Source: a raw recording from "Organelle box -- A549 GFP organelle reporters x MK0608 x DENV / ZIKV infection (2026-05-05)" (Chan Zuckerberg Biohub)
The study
Live A549 human lung adenocarcinoma cells, carrying a GFP organelle marker and an mCherry virus reporter, are filmed with or without dengue or Zika virus, and with MK-0608 (an inhibitor of viral genome replication) or DMSO vehicle.

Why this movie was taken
It is one field of the uninfected, 30 µM MK-0608 condition; with this marker the archive also has uninfected DMSO and Zika-infected DMSO wells. Top left: GFP-G3BP1, a stress granule marker (maximum projection, perhaps not the whole cell depth). Top right: label-free phase, one plane. Bottom left: mCherry pAL17, a Zika translocation sensor; from general knowledge, such sensors are anchored in the endoplasmic reticulum and move into the nucleus once cut by viral protease. Bottom right: merge, GFP green, mCherry magenta. Spinning-disk confocal, 0.353 µm per pixel; 4 frames at 0, 6, 12 and 18 h after the first. Time of drug addition is not stated. Cells can move, divide or detach unseen between frames. Fluorescence has gamma 0.7 and fixed contrast, and may saturate; bleaching, drift and focus are uncorrected. Fields of one well may overlap and are not independent replicates. Not chosen for its content; it may be uneventful.

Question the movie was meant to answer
Without virus but with MK-0608, how do G3BP1 distribution, sensor location and the cells' appearance and number compare across 18 h, if they change at all?

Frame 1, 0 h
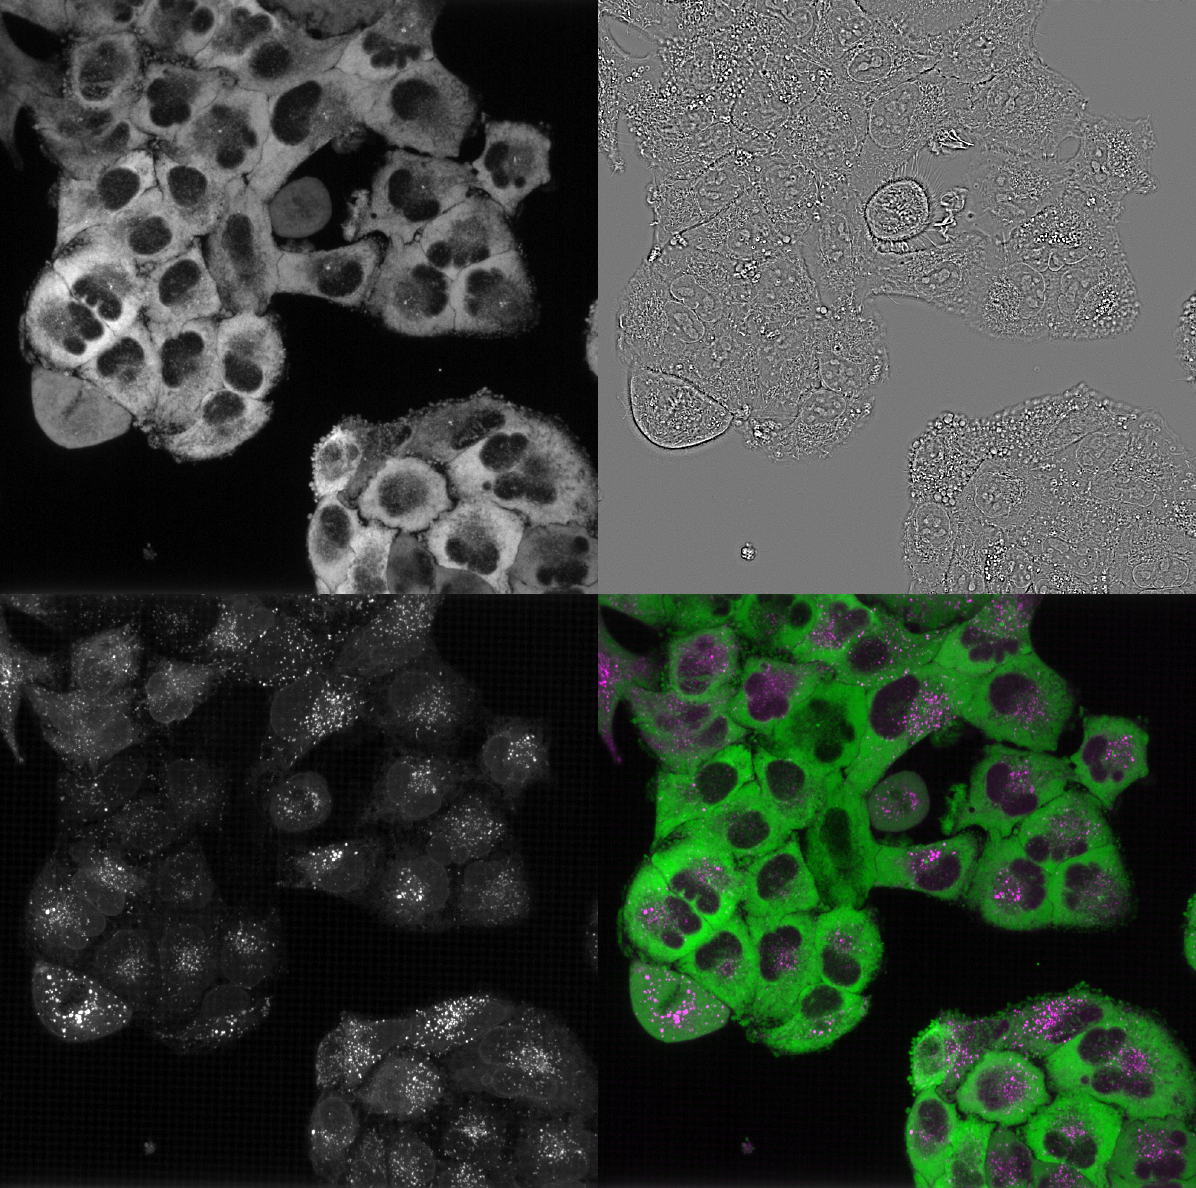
These A549 lung epithelial cells grow as cohesive islands, with open substrate for the edge cells to spread into. G3BP1 is a cytosolic RNA-binding protein; when stress stalls translation, it normally condenses with released mRNA into stress granules. The mCherry sensor should stay tethered to the ER unless viral protease frees it to enter the nucleus. MK-0608 is a nucleoside analogue aimed at viral RNA polymerase, so with no virus present this well tests whether the drug itself stresses cells, stops division or shifts the sensor.

At this first time point the cells look largely unstressed. G3BP1 fills the cytoplasm diffusely and is excluded from nuclei, many of them lobed or indented. Many cells hold one or a few small specks in the pale zone beside the nucleus, where the centrosome and Golgi usually sit, but none shows the many large granules of a strong stress response. The sensor gathers in puncta in the same zone, probably lysosomes or aggregates, and also outlines many nuclei faintly, as an ER anchor would predict because the nuclear envelope is continuous with the ER. A weak haze over the nuclei sets the baseline for uncleaved sensor.

The cells are also cycling: two have rounded up or domed and lost the G3BP1-free nucleus. In the one at the island edge a dark bar fits chromosomes aligned at metaphase. In the one in the gap the dark zone is a patchier shape ringed by sensor puncta, which fits prometaphase or a tilted plate. Fine retraction fibres still anchor this second cell.

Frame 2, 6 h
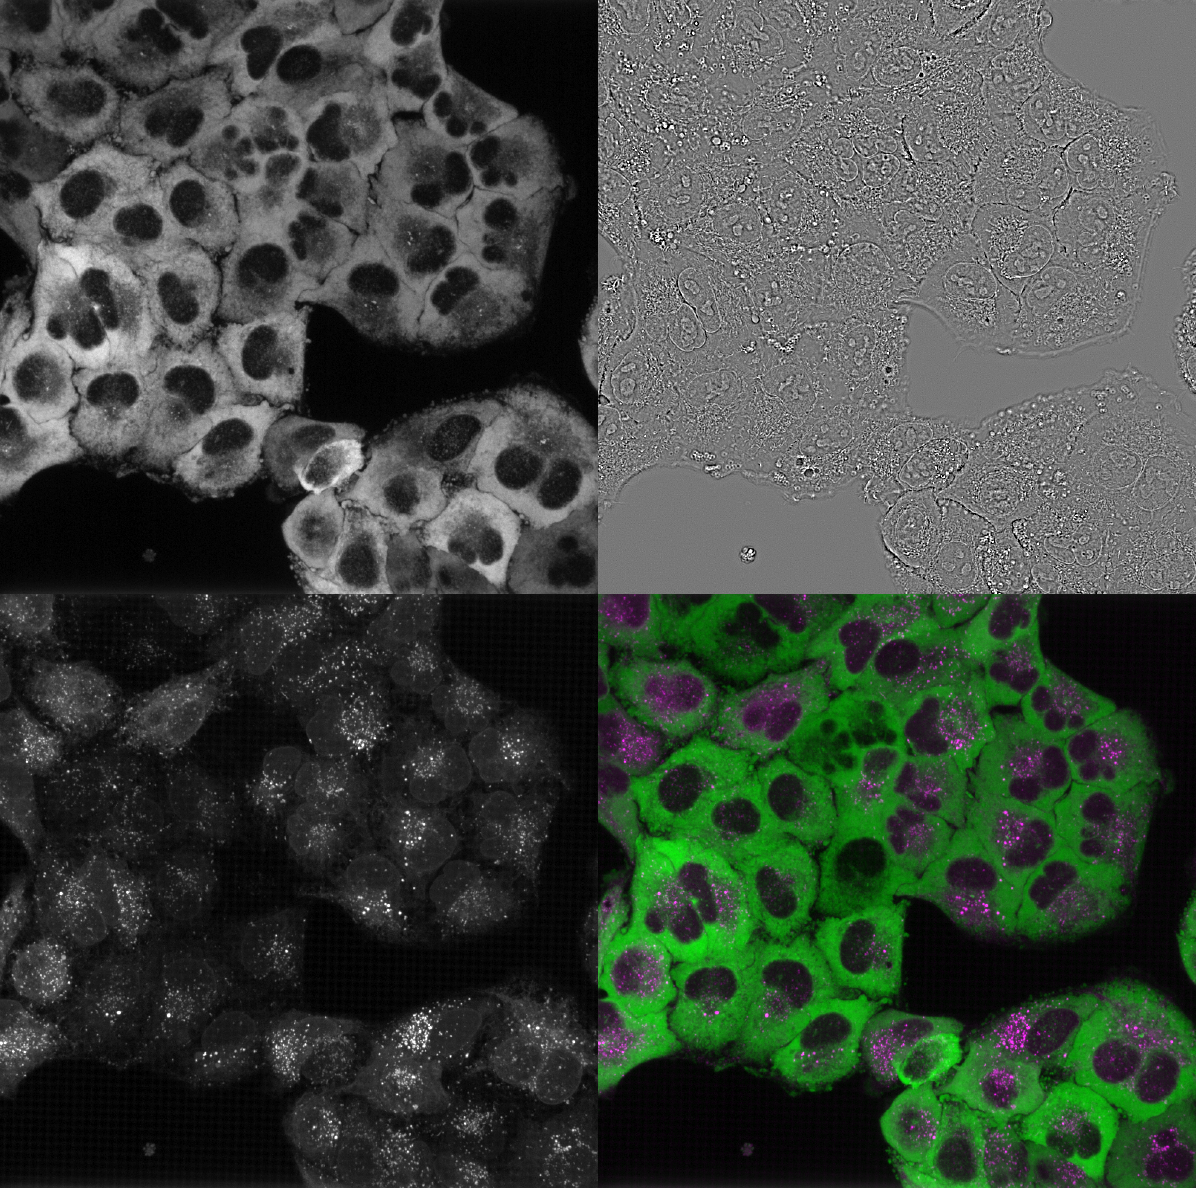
The epithelium is spreading and closing its gaps, and it shows little sign of stress. Cells now cover about three quarters of the field, up from under two thirds. The opening inside the upper island has filled with cells, edge cells have flattened behind a broad, smooth lamella, and the two islands now touch through a narrow bridge. That points to working adhesion and actin-driven migration, probably helped by division.

Both rounded mitotic cells are gone. Two neighbouring cells rich in sensor puncta now sit near the former edge metaphase and are probably its daughters; small cells in the filled gap may come from the other. A third division probably began and ended unseen: one of the cells almost without sensor, which had a single lobed nucleus, is replaced by two adjoining sensor-poor cells whose nuclei are each broken into several small bodies. That fits chromosomes missegregating, or the nuclear envelope re-forming around separate groups of them.

G3BP1 stays diffuse, with only sparse specks and one brighter focus where the nuclei of two adjoining G3BP1-rich cells face each other, so there is no widespread granule assembly. A compact, G3BP1-bright cell at the bridge resembles one seen at the lower island's edge at 0 h, so it may not be newly stressed. The sensor remains punctate and nuclear haze stays weak, as expected without viral protease.

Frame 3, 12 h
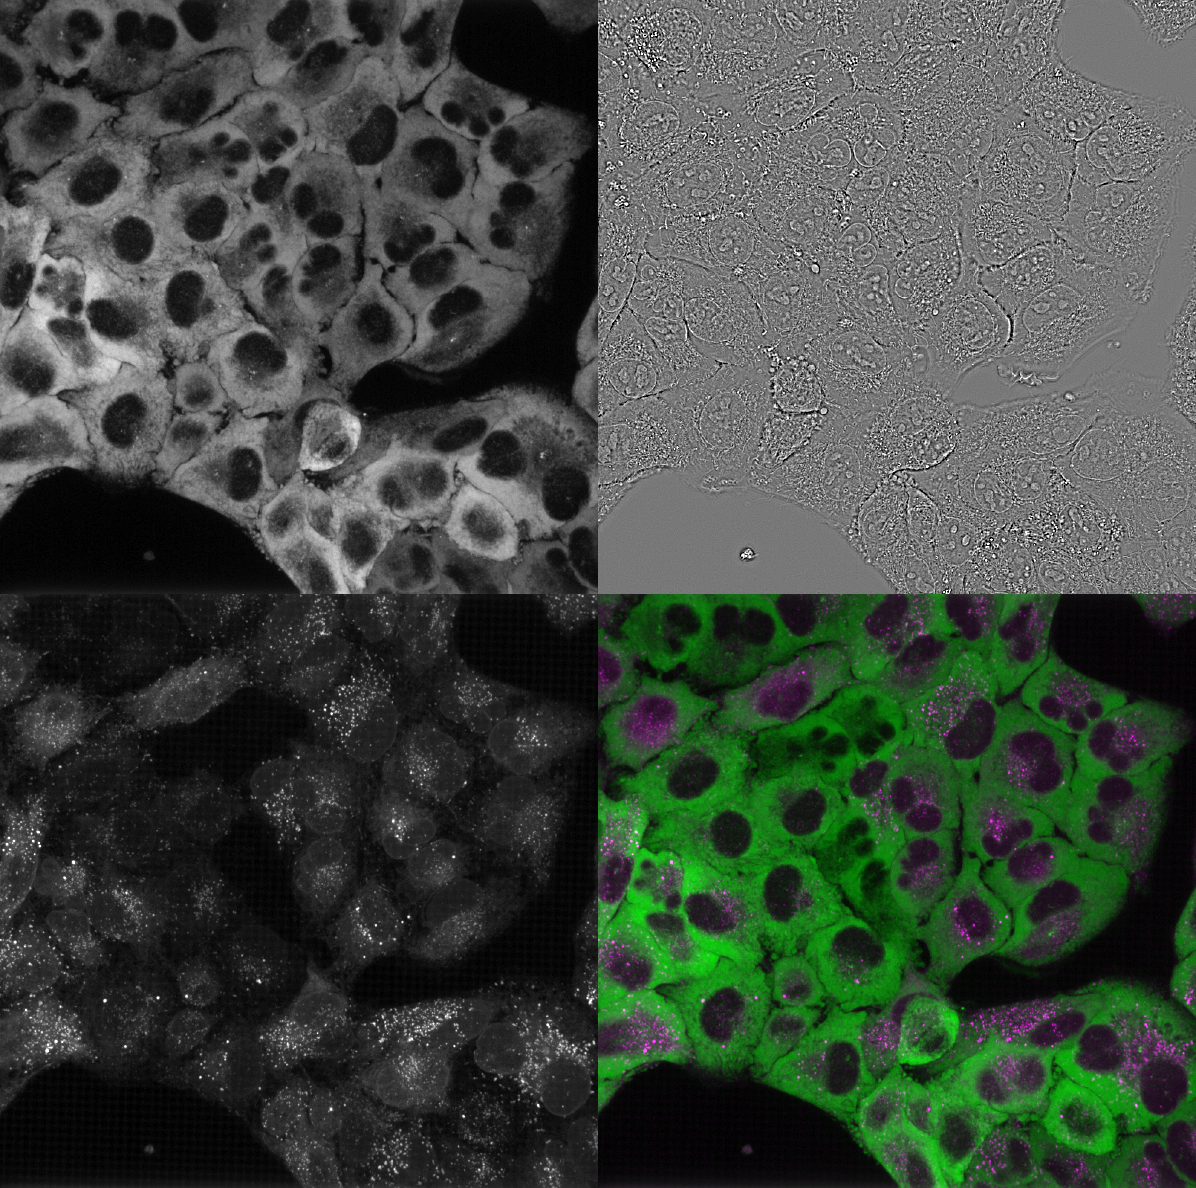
The epithelium keeps spreading and probably dividing, so the drug has stopped neither migration nor, it seems, the cell cycle. The narrow bridge has become a broad junction, the cleft between islands has shortened, and the lower margin now forms a smooth concave arc, as expected if actomyosin tension links the edge cells.

Two small, compact cells now lie side by side where larger cells stood, and are probably recent daughters. In the central sheet, the sensor-poor cell that had one rounded nucleus is replaced by two smaller sensor-poor cells with lobed nuclei, so low sensor expression seems to pass to daughters. One of the two adjoining G3BP1-rich cells has probably divided too, leaving two small bright cells, one with several tiny nuclear bodies and one with a narrow nucleus. Nuclei that look more fragmented after a probable division hint at chromosome missegregation. Uninfected vehicle wells of this experiment also contain lobed and multi-part nuclei, so these shapes alone do not implicate MK-0608.

G3BP1 remains diffuse, and the focus at the border of the two G3BP1-rich cells is gone. The compact bright bridge cell persists, partly overlying its neighbours, so thickness may add to its signal. Sensor puncta and weak nuclear haze persist, with no clear nuclear shift.

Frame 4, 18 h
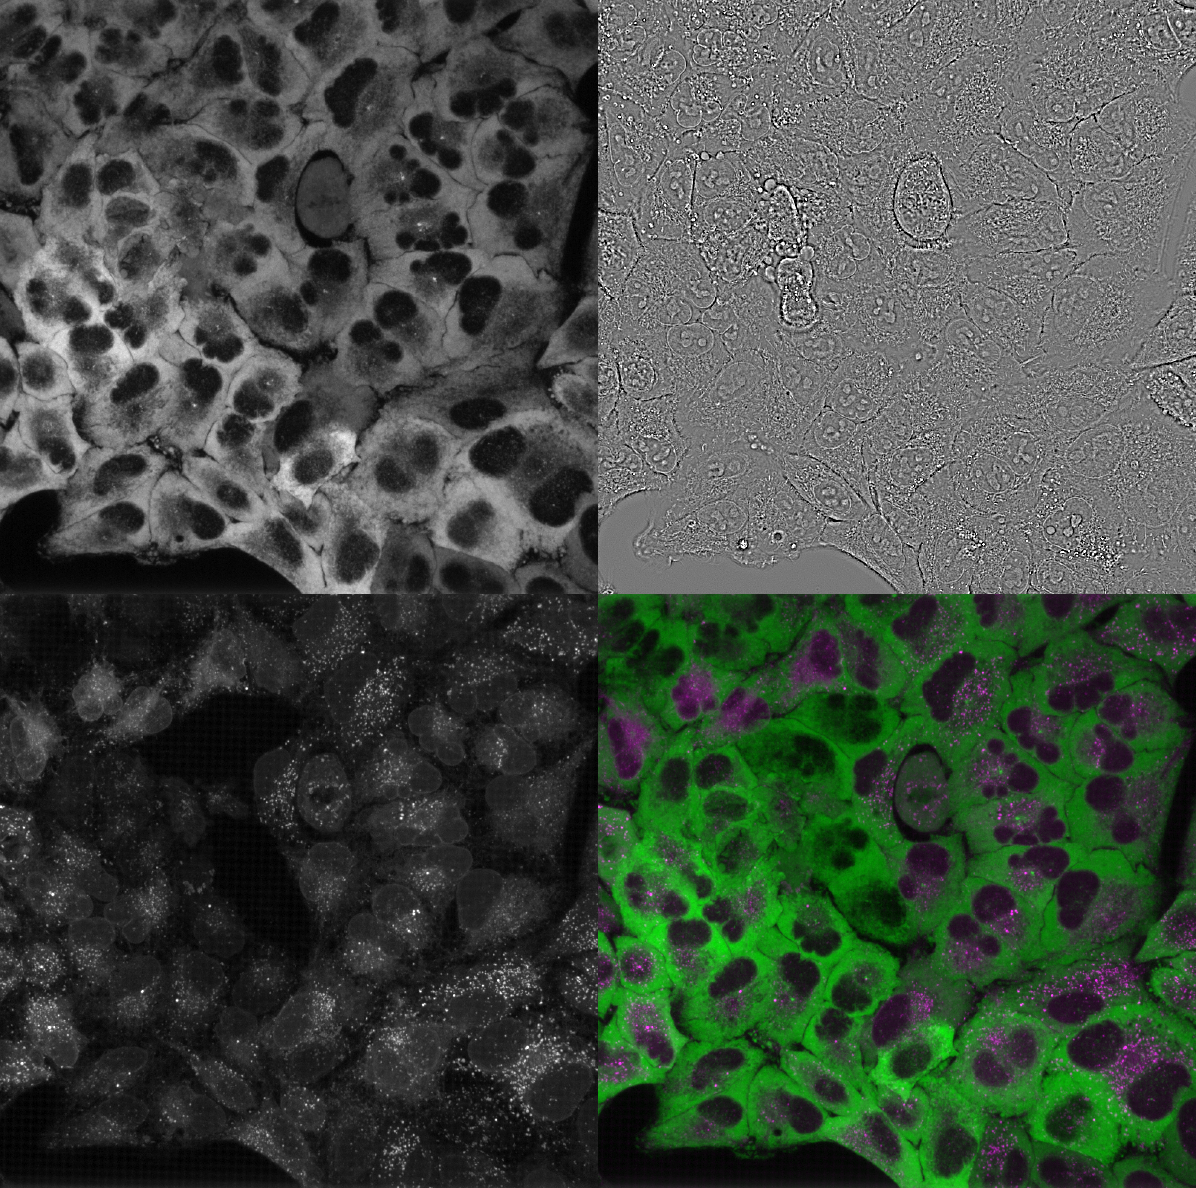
The sheet now covers about nine tenths of the field and cells still enter mitosis, so 30 µM MK-0608 has not visibly blocked migration or mitotic entry. Cells have closed the cleft between islands and advanced into the lower gap, where the smooth arc is now uneven. In the central sheet, one large rounded cell has pulled back from its neighbours; G3BP1 fills its former nuclear space except for a dark central bar, and sensor puncta surround that zone, fitting chromosomes near metaphase. A second cell, cut off by the edge of the field, has a similar sensor-free centre and no clear G3BP1-free nucleus, and may be in mitosis too.

Some loss may offset division: phase shows blebbed, refractile bodies over the left sheet, probably a dying or extruding cell.

The compact G3BP1-bright cell has probably flattened into an angular cell with a clear nucleus. It remains bright, so high expression now seems likelier than thickness alone.

Several cells carry one or a few G3BP1 foci beside nuclear lobes. They are no denser than at 0 h and far short of a broad stress granule response. Lobed nuclei remain common, but they were present from 0 h. The sensor stays mainly punctate, and its nuclear signal has not risen relative to the cytoplasm. Its brightest puncta have dimmed by about 30% since 0 h, as they also do in uninfected vehicle wells, so bleaching or ordinary turnover explains this better than the drug.

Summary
A549 cells form a cohesive epithelium whose edge cells spread into open substrate while other cells divide. At 0 h, two islands flank a gap, and two cells are in mitosis, one with a clear metaphase bar. By 6 h both have left mitosis, the opening in the upper island has filled, edge cells have broad lamellae, a narrow bridge joins the islands, and a sensor-poor cell has probably divided into two with fragmented nuclei. By 12 h the bridge is a wide junction, and small paired cells are probably recent daughters. By 18 h the sheet is nearly confluent, with another cell near metaphase and blebbed bodies that probably mark a dying or extruding cell.

G3BP1, which would condense into stress granules if translation stalled, stays mostly diffuse and outside interphase nuclei, with only sparse foci. The sensor, with no viral protease to cut it, remains mainly punctate in the cytoplasm, with weak nuclear haze throughout. The epithelium therefore keeps its adhesion, migration and ability to enter mitosis in 30 µM MK-0608.

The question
The movie answers largely. G3BP1 is mostly diffuse in all four frames, and small foci are no denser at 18 h than at 0 h. The sensor's nuclear signal stays near 0.9 to 1.0 times that of the cytoplasm around the nucleus. In a Zika-infected vehicle field, the same foci become several times denser and the sensor ratio reaches about 1.7 by 18 h, so neither change would have been missed. Cell cover rises from 64% to 92% and cells from roughly 45 to 70, through division plus migration, whose shares cannot be separated. G3BP1 dims by nearly a fifth and the brightest sensor puncta by about 30%; both also dim in two uninfected vehicle fields, so bleaching or turnover is likelier than a drug effect. Those fields also spread similarly (52–64% to about 90%) and show the same sparse foci, punctate sensor and lobed nuclei. The movie thus argues against strong toxicity. Rough nuclear counts rose 1.3 to 1.6-fold in two drug fields and 1.8 to 1.9-fold in the vehicle fields, but too few fields with different starting densities were compared to call this slower growth. Six-hour gaps could also hide brief granules.

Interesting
1. Many nuclei are lobed or split into several bodies from 0 h, and some look more fragmented after a probable division: a sensor-poor pair at 6 h, and at 12 h another sensor-poor pair and a G3BP1-bright cell. This could reflect missegregation, a weak lamina or a trait of this line. Vehicle wells show such nuclei too, so the drug is not needed to explain them. The shapes are clear, the cause is not. Lamin and DNA staining with filming every few minutes, in drug and DMSO, would test it.

2. Sensor-poor cells stay clustered in the central sheet: two at 0 h seem to become three at 6 h and four at 12 h. Sensor-poor area grows with the sheet and stays near 8–9% of it, as expected if low expression is inherited without spreading to neighbours. They may be a clone that silenced or lost the sensor, which matters because such cells could be scored as uninfected. I am fairly confident of the patch and moderately of the inheritance. Lineage tracking, and sorting followed by PCR for the transgene, would test it.

3. Bright sensor puncta often gather beside nuclei, though an ER anchor predicts a reticular pattern; only the faint nuclear rims look ER-like. The puncta may be lysosomes digesting the sensor, where mCherry keeps fluorescing (PMC3931630), or aggregates. They occur in vehicle wells too, so the drug does not cause them. The puncta are certain, their identity a guess. LAMP1 and ER co-labelling, or bafilomycin, would help.

